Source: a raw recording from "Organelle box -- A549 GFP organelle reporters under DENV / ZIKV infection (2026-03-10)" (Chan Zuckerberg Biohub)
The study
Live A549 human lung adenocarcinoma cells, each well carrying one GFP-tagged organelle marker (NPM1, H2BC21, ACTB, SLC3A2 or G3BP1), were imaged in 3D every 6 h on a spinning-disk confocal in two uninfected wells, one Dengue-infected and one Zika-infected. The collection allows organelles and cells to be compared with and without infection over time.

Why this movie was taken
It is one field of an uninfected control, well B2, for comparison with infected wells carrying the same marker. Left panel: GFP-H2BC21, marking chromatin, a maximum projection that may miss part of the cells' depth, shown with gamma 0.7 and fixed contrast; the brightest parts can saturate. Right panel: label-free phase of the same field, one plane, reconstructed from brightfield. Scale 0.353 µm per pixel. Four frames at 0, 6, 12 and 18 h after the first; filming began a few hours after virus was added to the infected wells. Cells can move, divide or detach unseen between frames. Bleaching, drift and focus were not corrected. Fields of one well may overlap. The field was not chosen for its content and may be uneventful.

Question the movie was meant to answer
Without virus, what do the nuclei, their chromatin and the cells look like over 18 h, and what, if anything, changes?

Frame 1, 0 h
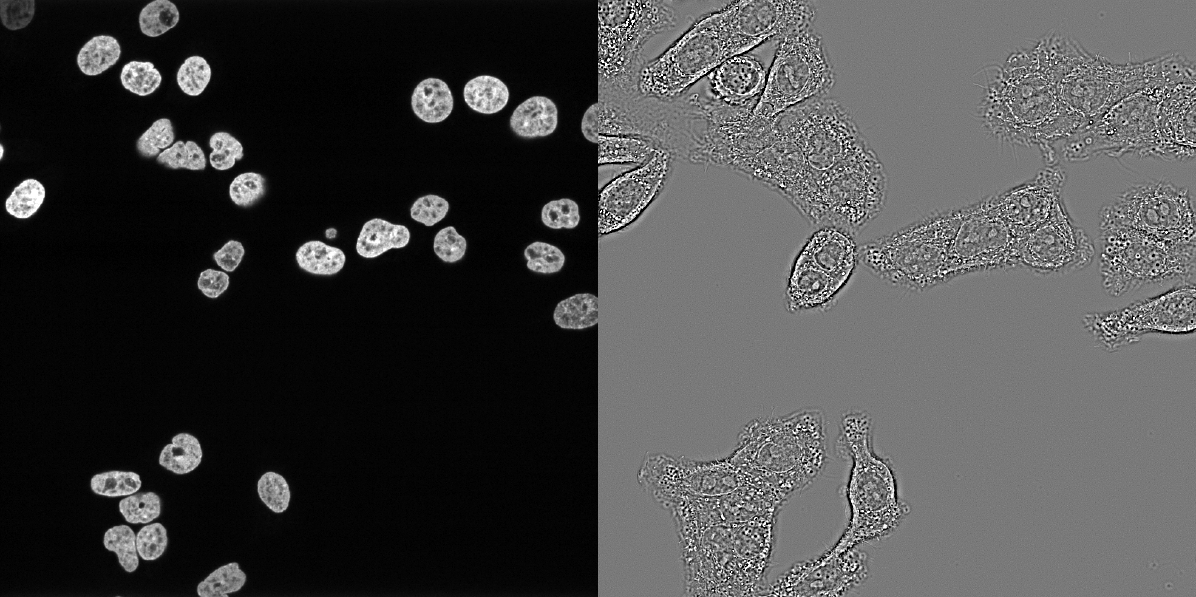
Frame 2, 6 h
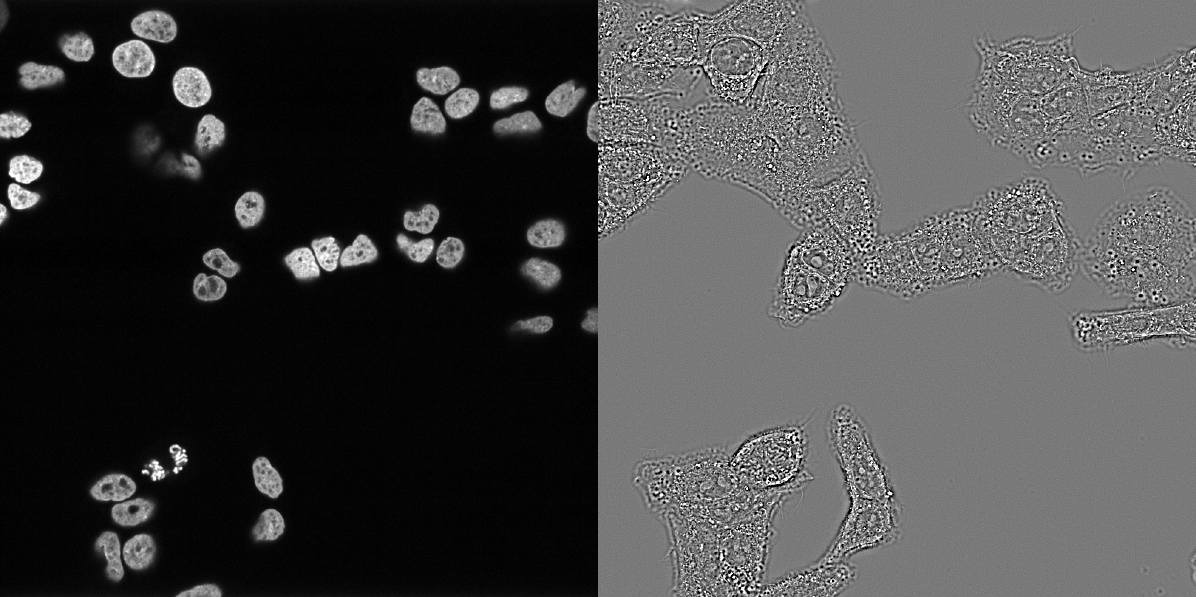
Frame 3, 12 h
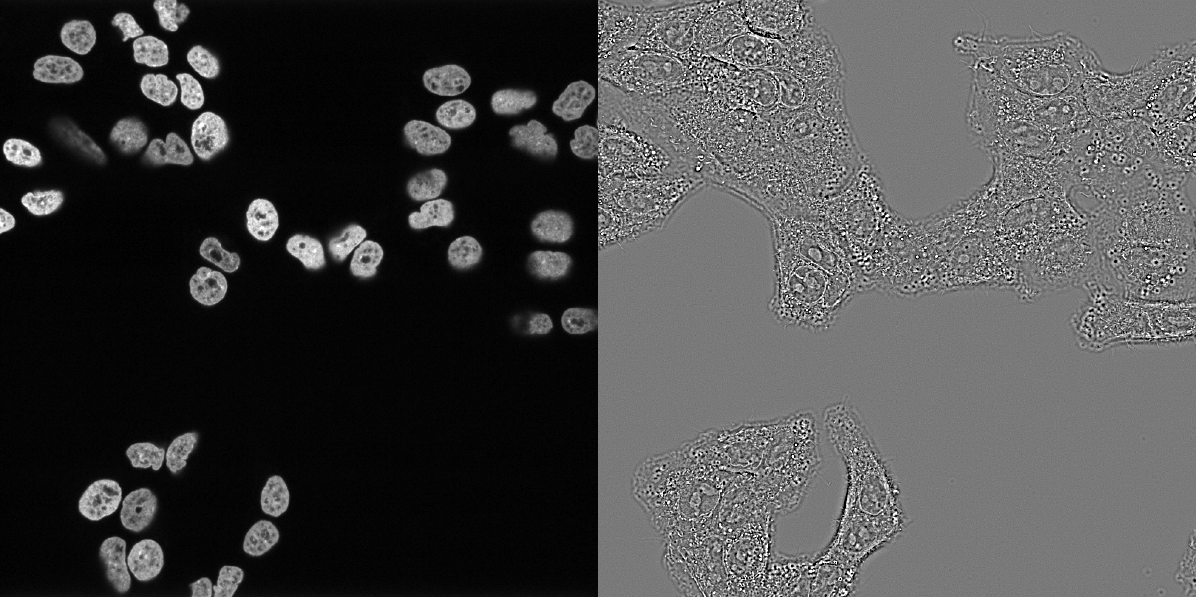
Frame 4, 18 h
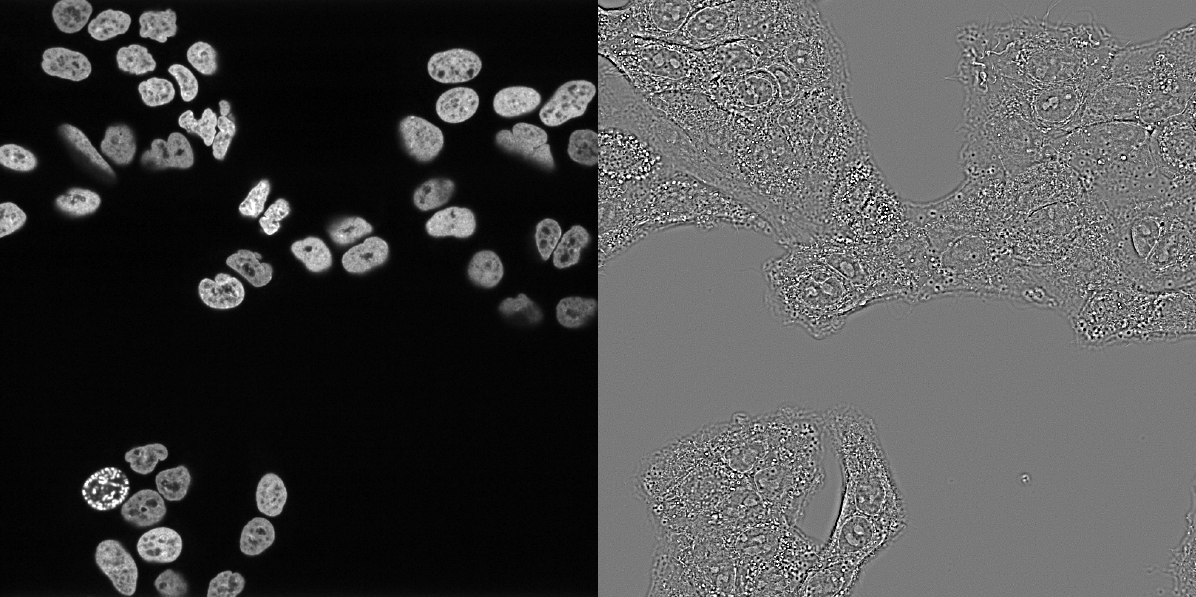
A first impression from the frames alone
A large smooth nucleus is replaced by two ragged, deeply lobed nuclei and a small chromatin body. Frames: at 12 h this place holds one large, rounded, coarsely mottled nucleus. At 18 h it holds two jagged, branched nuclei with a small separate or barely attached chromatin bud. The bridge pair that probably formed in the same interval is bright and irregular but has no such fragment. Established: lagging or bridging chromosomes can produce lobed nuclei and micronuclei. Inference: an error-prone division without any virus. Lobing from incomplete early G1 reassembly, or overlap of nuclei in the projection, could also explain it.

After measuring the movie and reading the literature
Smooth nucleus becomes two misshapen daughters without virus
In an uninfected culture, one smooth nucleus is replaced six hours later by two deeply lobed ones, one with a bud still attached, probably because the cell divided; other misshapen young nuclei here smooth out within six hours, so a chromosome error is not shown.

What speaks against the first reading comes first. The target is in the last frame, so whether its lobes last cannot be tested. Elsewhere the test could be run: of presumed fresh daughters followed by proximity with solidity below 0.93, five of five were rounder 6 h later. Three were in the same uninfected well, one in this movie; one of the five was defocused and one was cut near the edge. A ragged nucleus at a single time is therefore weak evidence of a failed division.

The event itself is real. At 12 h one rounded nucleus of about 182 µm² and solidity 0.98 is present. At 18 h two nuclei of about 108-117 and 96-110 µm², solidity 0.80-0.84 and 0.82-0.85, hold its place. The other new pair scores 0.94 and 0.92 and the frame median is 0.954. This is one event.

The small chromatin body is not shown to be separate. It is a 16-20 µm² lobe with about 7% of the pair's signal and a bright neck about 2 µm wide. A slanted profile and the row means do dip near the neck, and a maximum projection could make touching objects look joined. It could also deepen or merge lobes by overlap. An attached bud is the safest description.

Division is inferred. Six of six other matched neighbours have a partner at 18 h, leaving no spare nucleus. Pair signal is 1.30 times the mother's and 1.34 times in the second division, but matched objects vary from 0.74 to 1.81, so signal neither supports nor refutes division or chromatin loss. No mitotic figure was caught and cell borders are unreadable.

Cause is untested. Transient early-G1 shape is somewhat favoured. Segregation error remains possible: both daughters are deeply lobed, the bud is discrete, and in uninfected1_5 nuclei with fragments stayed lobed for 6-12 h. Irregular young nuclei appear by eye in four of five movies opened, including three of three uninfected fields, without a blinded count. No comparison with infection is made.

The record has no paper. The nearest work opened, PMC2851613, already shows attached buds forming at mitotic exit in HeLa H2B-GFP, with and without visible bridges; spontaneous errors are counted in MCF10A (PMC12695650). What remains is one ordinary example in untreated A549, and a caution that nuclear shape soon after division varies without virus.

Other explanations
1. Segregation error (about 35%): for, the deep lobes in both daughters and the bud; none of the five smoothing daughters shows so discrete a bud. Against, no bridge, laggard or free micronucleus seen. Needs minutes-spaced frames and centromere or lamin label; cannot be run.
2. Overlapping neighbours or mother moved away undivided (about 8%): 6 of 6 neighbours matched, but the daughters and the bud are seen only in a projection. Not excluded.
3. One cell with a fragmented or divided nucleus, failed cytokinesis, or early death (about 5%): interphase texture and no condensed bright pieces, but borders unreadable in phase.
4. Acquisition artefact or multipolar division (about 2%): other nuclei in the frame are sharp, saturation below 0.1% of the panel; no third daughter seen.

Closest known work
PMC2851613 (opened, passages), nearest: HeLa H2B-GFP time-lapse; buds form at mitotic exit from bridges (29% of buds), without visible bridge (28%), or in interphase (43%). Same: H2B-GFP and attached buds after division. Differs: HeLa, hydroxyurea, far denser sampling. What is left as new: only that it is seen in untreated A549, one event.
PMC12695650 (opened, passages): spontaneous anaphase bridges 5.1% and laggards 6.2% of mitoses, atypia in 6.2% of interphase cells. Differs: MCF10A.
PMC4718638 (opened, passages): persistent bridges may give misshapen daughter nuclei or micronuclei. Differs: bridges seen directly.
PMC7289584 (opened, no matching passage; abstract): envelope reassembly and segregation failing to coordinate gives aberrant nuclei.
PMC11647624 (not opened, abstract): vimentin makes lobulated cancer nuclei, a non-mitotic cause.

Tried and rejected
Integrated signal as a test of division or chromatin loss: ordinary matches vary as much. Automatic solidity count: finds the visible ragged nuclei in uninfected1_5 (0.66-0.88) but also merged and blurred ones, so no rate. First seeded split cut one daughter in two; redone. The 6 h trio as an example of smoothing: not measurable in isolation at 6 h and changed little by watershed, dropped. Connectivity test of the neck ended at a seed pixel, so not used. DENV_4 frame 4 is dim, unmeasured.

